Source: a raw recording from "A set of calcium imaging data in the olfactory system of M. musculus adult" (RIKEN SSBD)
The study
In vivo two-photon GCaMP imaging of the adult mouse olfactory system (sensory neuron cell bodies, their axon terminals in olfactory bulb glomeruli, and mitral/tufted cells), comparing activity during nasal airflow and during odors at several dilutions.

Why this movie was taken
It is one of a series of repeated trials on one field (anterior3) at airflow rates of 50 to 300; this is rate 300 (probably mL/min), trial 3. GCaMP (variant not recorded) reports calcium in olfactory sensory neuron axon terminals in glomeruli. Both panels show the same 509 x 509 µm field, 1.99 µm per pixel. Left: fluorescence in gray, fixed contrast, lightly smoothed. Right: dF/F against the mean of 0-9 s, blurred; black is no change, red, yellow and white are increases (+12%, +32%, +60% or more), blue and cyan decreases (-10%, -20%). 104 frames, 0.429 s apart, 0.0 to 44.2 s, 3-frame running mean. Stimulus times are not recorded; onset at about 13 s is inferred from other sampled trials, and its end is unknown. No motion or bleaching correction; single sniffs cannot be resolved and fast flicker or banding may be aliasing.

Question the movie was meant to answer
Does calcium in the sensory terminals change with nasal airflow, and if so in which glomeruli, when and in which direction?

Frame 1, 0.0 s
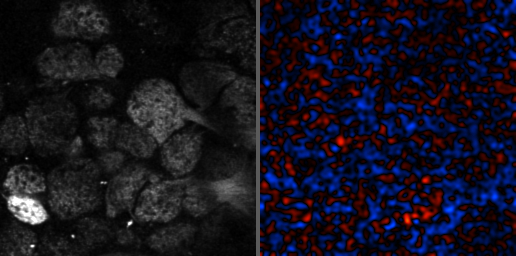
These are olfactory sensory neuron axons ending in the glomerular layer of the olfactory bulb. Each rounded territory is a glomerulus, where axons from neurons sharing one odorant receptor converge onto mitral, tufted and periglomerular dendrites. Bundles of axons fan into some of them, most clearly the tapering fascicle entering the large central glomerulus. The unlabelled gaps and small holes probably hold juxtaglomerular cell bodies, dendrites and vessels.

When receptors in the nose are activated, cAMP signalling depolarises the neuron, spikes reach the terminals, and calcium enters through voltage-gated channels and drives glutamate release; GCaMP reports that calcium. Other work shows that many sensory neurons also respond to mechanical force from air, so the trial asks whether strong airflow alone changes terminal calcium, and in which glomeruli.

For now the terminals are at rest, before the inferred airflow. Resting GCaMP signal differs greatly between glomeruli, with one near the field's edge far brighter than its neighbours, which may reflect expression or depth as much as resting calcium. Relative to baseline, most changes are noise-like speckle that ignores glomerular borders. One possible exception is a faint, patchy rise in the glomerulus beside the lower axon fascicle, perhaps spontaneous or breathing-related activity.

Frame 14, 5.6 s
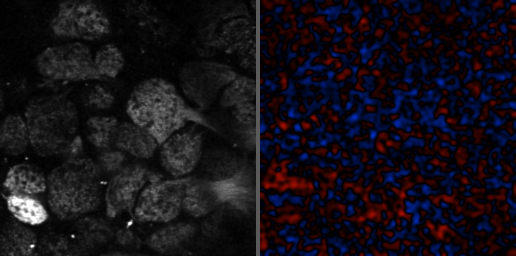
The sensory terminals stay near resting calcium, with no glomerulus showing a sustained rise or fall before the inferred airflow. The weak rise I flagged beside the lower axon fascicle faded within about two seconds, so it is better read as baseline fluctuation than as a response.

The glomerulus next to the brightest one wavers most clearly: it dips slightly around 3.9 s and is slightly raised at 5.6 s, and both changes spill toward its large, dim neighbour. In other work, breathing drives rhythmic sensory input to glomeruli even without added odor, so small inhalation-linked calcium changes are plausible here. But weak increases and decreases also form bands crossing several glomeruli, which fits breathing or tissue motion sampled line by line at least as well as receptor-specific input.

The unchanged resting pattern gives a usable baseline: an airflow response should fill a glomerulus, respect its border and outlast these brief swings.

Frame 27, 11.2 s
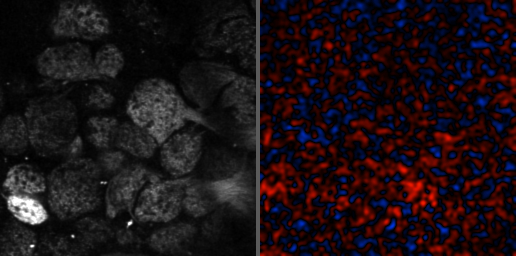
The sensory terminals drift slightly above baseline late in this interval, but no glomerulus yet shows a clear, border-respecting calcium response. Until about 8.6 s, weak rises and dips replace one another across neighbouring glomeruli. From 9.4 s the increases become commoner. At 10.3 s they spread across the large central glomerulus and its neighbours, then mostly fade there by 11.2 s.

The glomerulus beside the lower axon fascicle is the best candidate for real input: patchy increases recur in and around it from 9.4 to 11.2 s, though the hot spots shift and never fill it. The glomerulus next to the brightest one also rises again, spilling past its border as before.

A deeper breath could deliver mild odor or mechanical drive to many sensory neurons at once, but tissue movement or a small brightness shift would also produce this broad, banded rise. It precedes the inferred onset; because that time is uncertain, early airflow cannot be excluded. Persistence will be the test.

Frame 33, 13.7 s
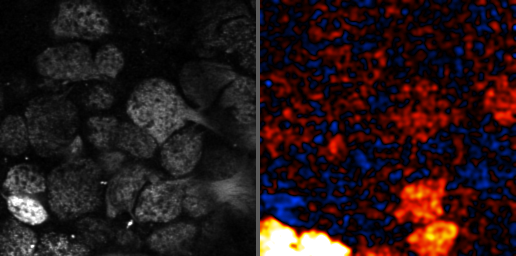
The sensory neurons feeding a subset of glomeruli have begun firing, and calcium enters their terminals: the first convincing response, matching the inferred onset of airflow. Two dim neighbours at the field's edge, just beyond the brightest glomerulus, rise abruptly at 13.3 s and exceed +60% by 13.7 s, and their terminals visibly brighten. The glomerulus beside the lower axon fascicle and the one below it then fill to roughly +15-20%, while the large central glomerulus and one at the opposite edge rise weakly. Frame averaging blurs these lags, so they may reflect response strength rather than sequence.

These rises respect glomerular borders, unlike the earlier patches, which had largely faded by 12.9 s and were probably not the start of this response. Such selectivity suggests that receptor identity sets sensitivity, through mechanical force or trace odor carried in the air; this trial cannot separate them. The brightest glomerulus dips by about 4% while its neighbour stays at baseline, so local movement or a reduced input specific to that glomerulus could explain the dip.

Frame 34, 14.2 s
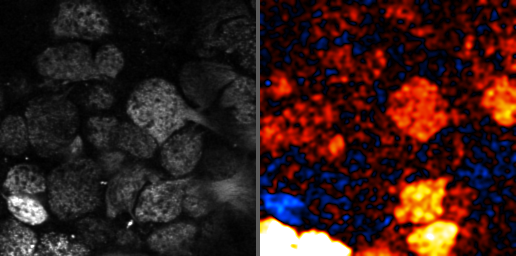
More sensory neuron populations now load their terminals with calcium, and responses already under way keep growing. The large central glomerulus changes from a patchy, weak rise to one filling it to its border at about +12-20%. The opposite-edge glomerulus climbs to roughly +20-30%, and the one beside the lower axon fascicle and the one below it reach about +25-40%. Continued spiking probably adds calcium faster than terminals clear it, though slow GCaMP kinetics and frame averaging also stretch the rise.

The round glomerulus touching the central one stays near baseline, which argues against a general brightness shift and for receptor-specific input. The fascicle entering the central glomerulus changes much less than the terminals, consistent with calcium entering mainly at release sites.

The dip deepens to nearly -10% and stays confined to the brightest glomerulus; the one touching it is still at baseline. Less spontaneous firing or presynaptic GABA-B inhibition, known from other work, could cause it; so could a small local focus shift.

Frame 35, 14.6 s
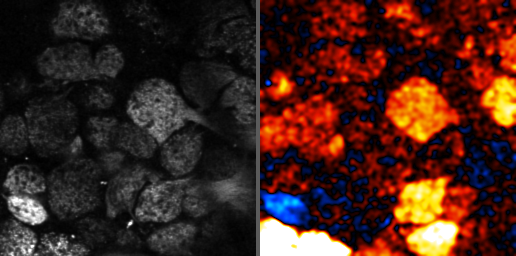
Sensory input is still building, and weaker glomeruli are joining the response as terminal calcium climbs. The central glomerulus rises from about +12-20% to +20-30% across its whole territory. The opposite-edge glomerulus and the one beside the lower axon fascicle reach roughly +30-40%, and the one below that about +50%.

The large dim glomerulus on the side away from the central axon fascicle, and its smaller edge neighbour, strengthen to about +10-15%. A small compact territory beside them and a dim patch near the same edge reach about +20%. Stronger or longer drive probably brings less sensitive neuron populations above noise, though slow GCaMP kinetics and frame averaging can imitate this graded recruitment.

A weak rise now also reaches the neck of the central fascicle, perhaps spike-driven axonal calcium or blur from the terminals. The round glomerulus touching the central one still barely responds, so input remains selective. The brightest glomerulus stays reduced; its cause is unresolved.

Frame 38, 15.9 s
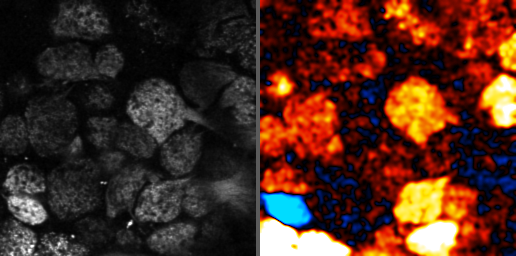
Terminal calcium now moves in opposite directions in neighbouring glomeruli. The brightest glomerulus falls steadily from about -10% to -20% or below, dimming evenly up to its border, while the glomerulus touching it, at baseline until 14.2 s, climbs to about +14%. This split, with continued strong rises just beyond, makes a shared focus or brightness shift a weak explanation. The fall probably reflects lost tonic input: these sensory neurons may have been firing at rest, and airflow could suppress them or wash away an ambient odor. Resting activity that differs between glomeruli and depends partly on sensory neuron firing is known from awake mice [PMC13116878]. Presynaptic GABA-B inhibition is possible, but it is thought to act mainly within a driven glomerulus [PMC7335155], and this one shows no excitation.

Activated glomeruli no longer behave alike. The central one and the one beside the lower fascicle nearly level off, suggesting calcium entry is approaching balance with clearance. The opposite-edge glomerulus keeps climbing, to about +45-55%, its smaller neighbour along that edge reaches +30%, and the glomerulus below the lower-fascicle one nears +60%.

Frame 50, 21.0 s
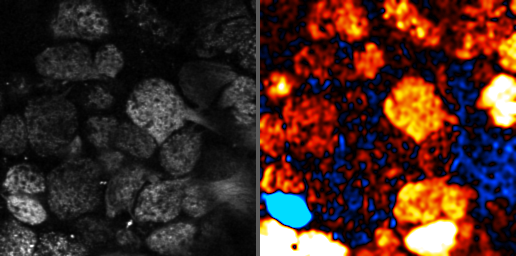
The sensory neurons stay driven for five more seconds, but their input does not stay constant. The first two responders weaken although they remain beyond the top of the relative scale: their terminal fluorescence loses about a quarter to a third of its rise, as expected if strongly driven cilia adapt or terminals are presynaptically inhibited. The glomerulus below the lower-fascicle one and the opposite-edge glomerulus keep building slowly instead, near +55-60%. The brightest glomerulus falls further, to about -40%, so its loss of signal deepens while others are excited.

Moderate responses also diverge. The central glomerulus sags slightly, from about +27% to +24%, and the lower-fascicle glomerulus from about +38% to +25%, while its small fascicle-side neighbour climbs from about +20% to match it by about 19 s. The large dim glomerulus fades from about +14% to +8%, and a small bright patch at its border loses a +20% rise entirely. Bleaching alone would not make neighbours diverge; receptor-specific adaptation could.

A weak decrease of about 3% also spreads through the dim region between the two fascicles. It follows no clear glomerular border, so slight focus drift or altered blood flow is as likely as reduced axonal calcium.

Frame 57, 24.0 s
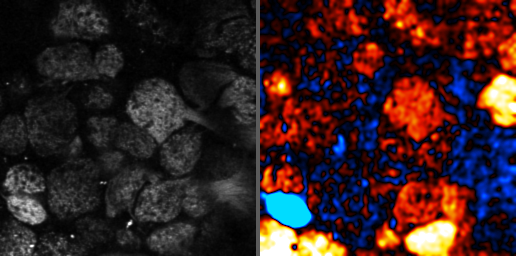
The activated sensory neurons are losing drive, and calcium clearance from their terminals now exceeds entry. The central glomerulus eases from about +24% to +18% by 23.6 s, then drops to about +14% by 24.0 s. The lower-fascicle glomerulus falls similarly, to about +10%, while its small fascicle-side neighbour holds slightly higher. The first two responders lose calcium fastest: the one farther from the edge gives up more than half its rise between 22.7 and 24.0 s, so even the strongest inputs are ending.

A slow sag could be adaptation or presynaptic inhibition, but this quicker, shared fall, starting at about 23.2 s, probably means that airflow has just stopped or weakened, about 10 s after the inferred onset. Repeat trials at this rate fall at the same time. Terminals would then pump calcium out while GCaMP releases it slowly.

The brightest glomerulus holds near -40%, so its suppression has not yet begun to reverse. The diffuse decrease between the fascicles also persists. It appears in repeat trials too, so a change tied to airflow, such as altered blood flow or posture of the tissue, fits better than random drift.

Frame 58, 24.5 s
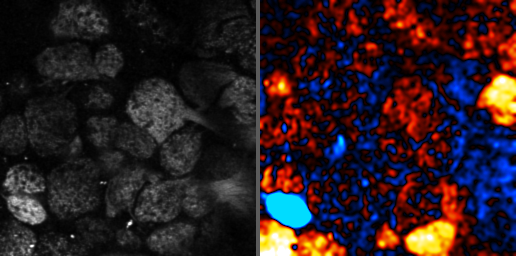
Terminal calcium keeps falling quickly in the moderately driven glomeruli, as expected if the sensory neurons have largely stopped firing and pumps are clearing what entered. The central glomerulus drops from about +14% to +7% and breaks into patches. The lower-fascicle glomerulus nears baseline inside, keeping only a weak rim, and the small round glomerulus in the upper field loses most of its weak rise. This continued fall strengthens the case for airflow ending or weakening over slow adaptation.

Recovery is not uniform. The small fascicle-side neighbour, which once matched the lower-fascicle glomerulus, still holds about +8-10%. One of the first two responders halves again, to about +20%, although its rise had been the largest, so response size does not set the decay; receptor populations probably differ in how long they fire. The opposite-edge territory also starts to split: the half nearer the axon fascicles falls from about +42% to +27%, the other half only from +50% to +43%.

The brightest glomerulus remains near -40%: its suppression shows no rebound yet.

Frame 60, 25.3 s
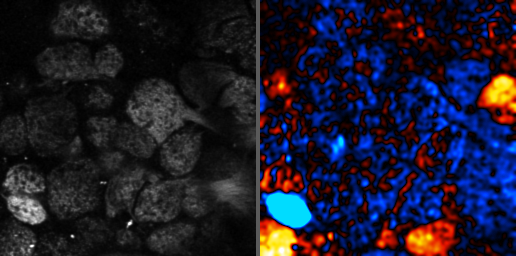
Most glomeruli have now lost their airflow-evoked calcium, leaving only a few populations of terminals well above rest. The central glomerulus passes from a patchy +7% through baseline to a few percent below it, and the lower-fascicle glomerulus does the same. Its small fascicle-side neighbour, which had lagged, fades to baseline, so its extra activity outlasted theirs by only about a second.

Clearance now differs sharply between former strong responders. The first responder farther from the edge, whose rise was the largest of all, is nearly empty at about +5%, while the other still holds near +38%. The glomerulus below the lower-fascicle one falls to about +17%. In the opposite-edge territory the half nearer the fascicles drops to about +10%, but the other half stays near +30%. Calcium load therefore does not predict how long calcium lasts; continued firing in some receptor populations does better.

The slight undershoot might reflect reduced spontaneous firing, but it merges with the diffuse decrease outside glomeruli, so a focus or brightness change is more likely. The brightest glomerulus has just begun to recover, from about -40% to -35%, as excitation ends elsewhere; the relative scale still shows it at its floor.

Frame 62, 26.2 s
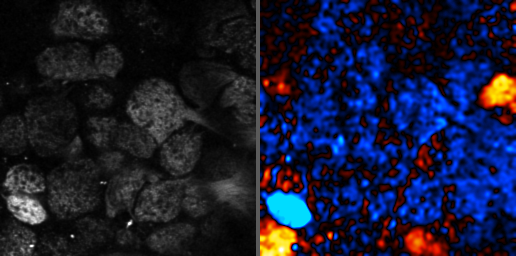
The remaining active terminals now separate into populations that clear and populations that hold their calcium. The opposite-edge territory behaves as two inputs: the half nearer the axon fascicles empties to about +4%, while the other half stays near +29% up to a sharp internal border. Two abutting glomeruli with different receptors are the likeliest reason, because mixed glomeruli are uncommon when OMP is present [PMC6265328]. The persistent population probably keeps firing, perhaps because odor lingers at its receptors, or clears calcium more slowly. The glomerulus below the lower-fascicle one falls from about +17% to +7%, keeping about +15% only on one side, and the longer-lasting of the first two responders remains near +33%.

The central glomerulus settles a few percent below baseline. Its strongest loss follows the border near its fascicle, beside a thin rise in the round neighbour. This paired edge pattern fits a sideways tissue displacement of just under 1 µm, so the undershoot is weak evidence for reduced firing.

The brightest glomerulus is recovering: its terminals brighten from about -35% to -26%, suggesting that the tonic input returns as airflow-driven excitation ends.

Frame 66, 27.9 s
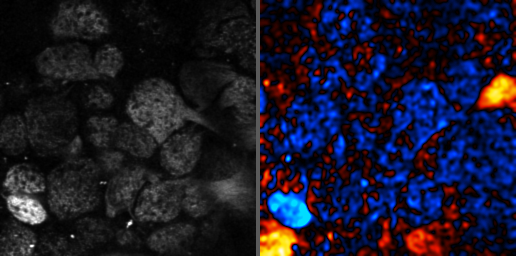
The brightest glomerulus keeps recovering. Its terminals brighten from about -26% at 26.2 s to -16% at 27.9 s, and the relative scale now shows this because parts of its interior rise above the -20% floor. Recovery began within about two seconds of the excited glomeruli starting their quick fall but proceeds more slowly, suggesting that tonic firing returns gradually, for example as receptors recover or an ambient odor comes back. The diffuse decrease elsewhere also lightens, but only by a few percent, so a small focus shift cannot account for it. Reversal argues against bleaching as the main cause of the dip.

The surviving responses have nearly stopped decaying: the persistent half of the opposite-edge territory holds near +28%, the longer-lasting first responder near +30%, and the glomerulus below the lower-fascicle one near +5-8%. Simple clearance should keep lowering them, so those neurons probably still fire.

The round neighbour's rise stays along one border, more like tissue displacement than new input.

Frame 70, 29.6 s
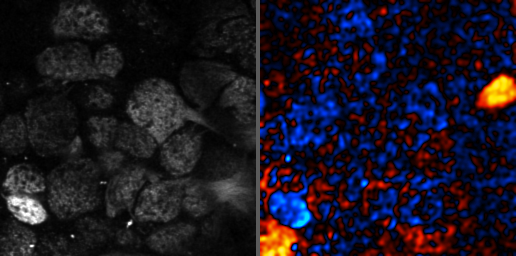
The tonic input to the brightest glomerulus is probably returning. Its terminals brighten steadily, from about -16% to -9% across most of the territory, with a stronger deficit left along one edge. The diffuse decrease elsewhere lightens too, but only by a few percent, so a shared focus or brightness shift explains only part of this recovery. The recovery takes seconds, whereas the moderately driven glomeruli lost their calcium within about two, which fits gradual resumption of firing or slow relief from presynaptic inhibition.

The persistent responders now separate. The half of the opposite-edge territory that kept its calcium holds near +29%, as expected if its sensory neurons keep firing, while the longer-lasting first responder starts to wane, from about +31% to +23%. The glomerulus below the lower-fascicle one stays weakly raised at about +5-8%, patchily and mainly on one side; weak residual firing or incomplete clearance could account for it.

The round neighbour's weak rise spreads inward from its border, but remains patchy and accompanies the general lightening, so it is not convincing new input.

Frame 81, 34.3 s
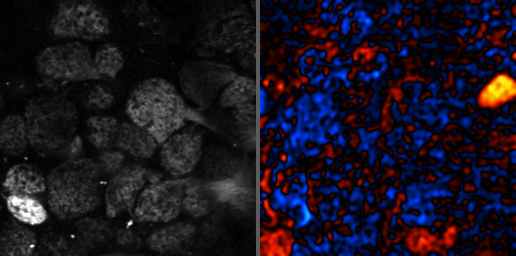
The two persistent inputs are parting: sensory neurons feeding the longer-lasting first responder are losing drive, while those feeding the persistent half of the opposite-edge territory still hold their terminals near +27%. The first responder falls from about +23% to +9% over nearly five seconds, much slower than the earlier shutdown of moderately driven glomeruli, so its firing is probably waning rather than stopping abruptly. Lingering odor or receptor-specific signalling could sustain the other population.

The glomerulus below the lower-fascicle one stays near +5-7% without further decay. Weak continuing input is more likely than slow clearance, though a focus change could contribute to so small a signal.

The brightest glomerulus keeps recovering, from about -9% to -3%, as if tonic input is nearly restored. Its remaining deficit follows one edge, with a thin rise on the opposite side, and a nearby bright spot develops a matching rise-and-fall pair. Slight sideways tissue displacement therefore explains part of this residue.

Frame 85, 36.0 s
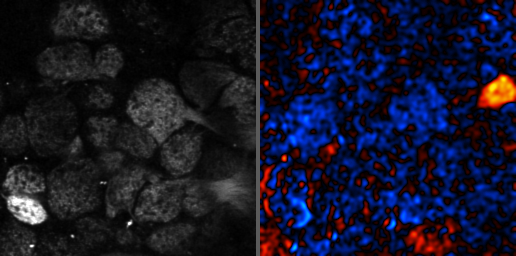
The last active sensory neurons keep driving their terminals, but the input is weakening slowly. The persistent half of the opposite-edge territory stays well filled but eases from about +27% to +23%, while the longer-lasting first responder becomes patchier at about +5-8%. The glomerulus below the lower-fascicle one still holds near +6%. The strongest of these stays far above its surroundings while much of the tissue slips below baseline, so a general brightness increase cannot explain it and lingering input remains likely.

The central glomerulus loses the thin rise along its margin and, by 36.0 s, falls a few percent below baseline across its territory. A renewed drop in resting firing is possible, but the large dim glomerulus, other territories and the gaps between them also show decreases, which favours a small focus or brightness shift.

The brightest glomerulus keeps its interior near baseline, with the deficit still confined to one edge. Its suppression has therefore largely reversed, and the edge residue still looks like tissue displacement.

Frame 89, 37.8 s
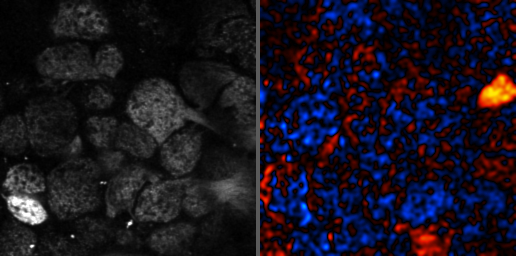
The sensory neurons feeding the persistent half of the opposite-edge territory still supply input: its terminals hold near +22-24%, without further loss in these two seconds. The glomerulus below the lower-fascicle one also stays weakly raised at about +6%, while the longer-lasting first responder keeps only weak patches. About 14 s after the quick shutdown elsewhere, this persistence still favours receptor-specific lingering drive, probably retained odor or prolonged signalling, over slow calcium clearance.

The central glomerulus returns from a few percent below baseline to a patchy mixture around it by 37.8 s, as many other territories lighten. Such a brief, shared dip fits a focus or brightness shift better than reduced firing. The lower-fascicle glomerulus stays about 4% low, little changed across the interval. Lower resting activity after its strong response is possible, but so is local tissue displacement, since paired rises and falls persist at nearby structures and along the brightest glomerulus's edges.

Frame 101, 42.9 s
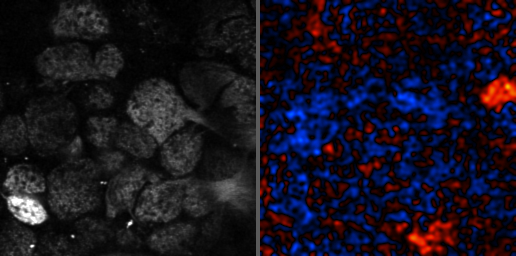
The last strongly driven sensory neurons are losing drive. Terminal calcium in the persistent half of the opposite-edge territory slips from about +24% to +14%, with most of the loss between 38 and 39 s. It still fills its territory, and this late decline, about 15 s after the quick shutdown elsewhere, looks like lingering input waning, perhaps as retained odor clears or receptor signalling ends.

The glomerulus below the lower-fascicle one does not follow: it stays patchy at about +4-8%, so residual input still differs between receptor populations, though a small focus change could sustain such a weak signal.

The lower-fascicle glomerulus nears baseline by 38.6 s and then fluctuates a few percent below it, which weakens the case for a lasting drop in resting activity. The central glomerulus dips again near 40 s, to about -4%, and stays patchily low, while the large dim glomerulus remains slightly reduced; slow drift remains likely. The brightest glomerulus's edge deficit softens by 42.9 s, leaving little sign of its earlier suppression.

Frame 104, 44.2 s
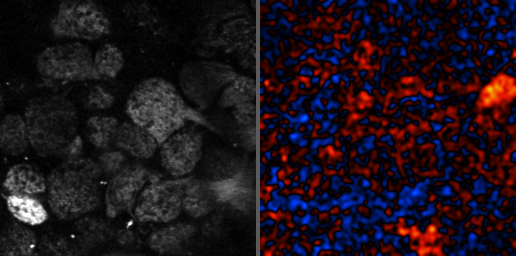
The persistent half of the opposite-edge territory still receives sensory input at the end of the trial: its terminals stay filled at about +14-16%, roughly half their level at 30 s. The last small upward step is not convincing renewed firing, because a similar weak rise crosses the central glomerulus, its neighbours and the gaps between them by 44.2 s, while a band of decrease lies across the lower glomeruli. Such bands ignore glomerular borders and fit breathing or tissue motion better than renewed firing.

The glomerulus below the lower-fascicle one keeps a patchy +7% despite the adjacent decrease, so weak residual input remains plausible. The brightest glomerulus stays near baseline, its suppression essentially over.

In this trial, strong airflow thus excited a subset of sensory inputs, reversibly reduced at least one, and left two raised some 20 s after most had recovered. Whether force or trace odor drove them remains open.

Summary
Olfactory sensory neurons sharing one receptor send their axons to common glomeruli, where spikes admit calcium that triggers glutamate release. GCaMP reports that calcium. From 0 to 12.9 s the terminals showed only small fluctuations that ignored glomerular borders. At 13.3-13.7 s two dim neighbouring glomeruli rose abruptly. By 14.6 s the central, opposite-edge and lower glomeruli had filled to their borders, while the brightest resting glomerulus fell, passing -20% by 15.9 s and reaching about -40%.

These opposing changes lasted until about 23.2 s. Meanwhile the first two responders and the lower-fascicle glomerulus adapted, while others kept building. Moderately driven glomeruli then returned near baseline within about two seconds, probably because airflow stopped. The brightest glomerulus began to recover at about 25 s, was halfway back by 27 s and nearly restored by 34.3 s. One first responder emptied at once; the other waned over about ten seconds. Half of the opposite-edge territory stayed near +28% until about 34 s and was still near +15% at 44.2 s, with a weak +7% left below the lower-fascicle glomerulus. Small late decreases elsewhere probably reflect drift or tissue movement.

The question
Largely yes. Terminal calcium changes selectively and in both directions. The 14.6 s frame shows it best: the first two responders, the opposite-edge, central and lower-fascicle glomeruli and the one below rise, while the brightest falls and others barely change. The gray panel confirms the strongest rise and the fall. At 24.5 s moderate responses are ending while the suppression remains; by 34.3 s both have largely reversed, except for a few lingering rises.

Stimulus times remain inferred, but three repeat trials at this rate start, end and map almost identically, which ties the changes to airflow. Single trials at rates 100 and 50 start at the same moment, but most excitation fades within seconds, and the suppression is shallower (about -25% and -18%). Sustained input therefore seems to grow with rate. None of these trials separates force from trace odor.

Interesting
1. The glomerulus brightest at rest was suppressed. Its recovery started about two seconds after excitation began to end elsewhere, but took several seconds longer. Its neurons may fire tonically, with airflow reducing their drive or removing an ambient odor. Presynaptic GABA-B inhibition is less likely, being largely intraglomerular in other work [PMC7335155]. The decrease is convincing and repeats across trials; its cause is uncertain. Imaging the same neurons' cell bodies, or blocking GABA-B receptors in the bulb, would separate these.

2. Decay did not follow response size: the first responder with the largest rise emptied within about two seconds, while its neighbour and part of the opposite-edge territory, with smaller rises, lasted far longer. Lingering odor or receptor-specific signalling could explain this. Confidence is high, since repeats agree. Filtered air, varied pulse lengths and cAMP-pathway mutants would test the cause.

3. The opposite-edge territory is two inputs: both halves rose together, but one emptied by about 27 s and the other persisted up to a sharp internal border, in all four trials. Two abutting glomeruli are likelier than one mixed glomerulus, which is uncommon when OMP is present [PMC6265328]. Confidence is fairly high; depth stacks and odor panels would settle it.

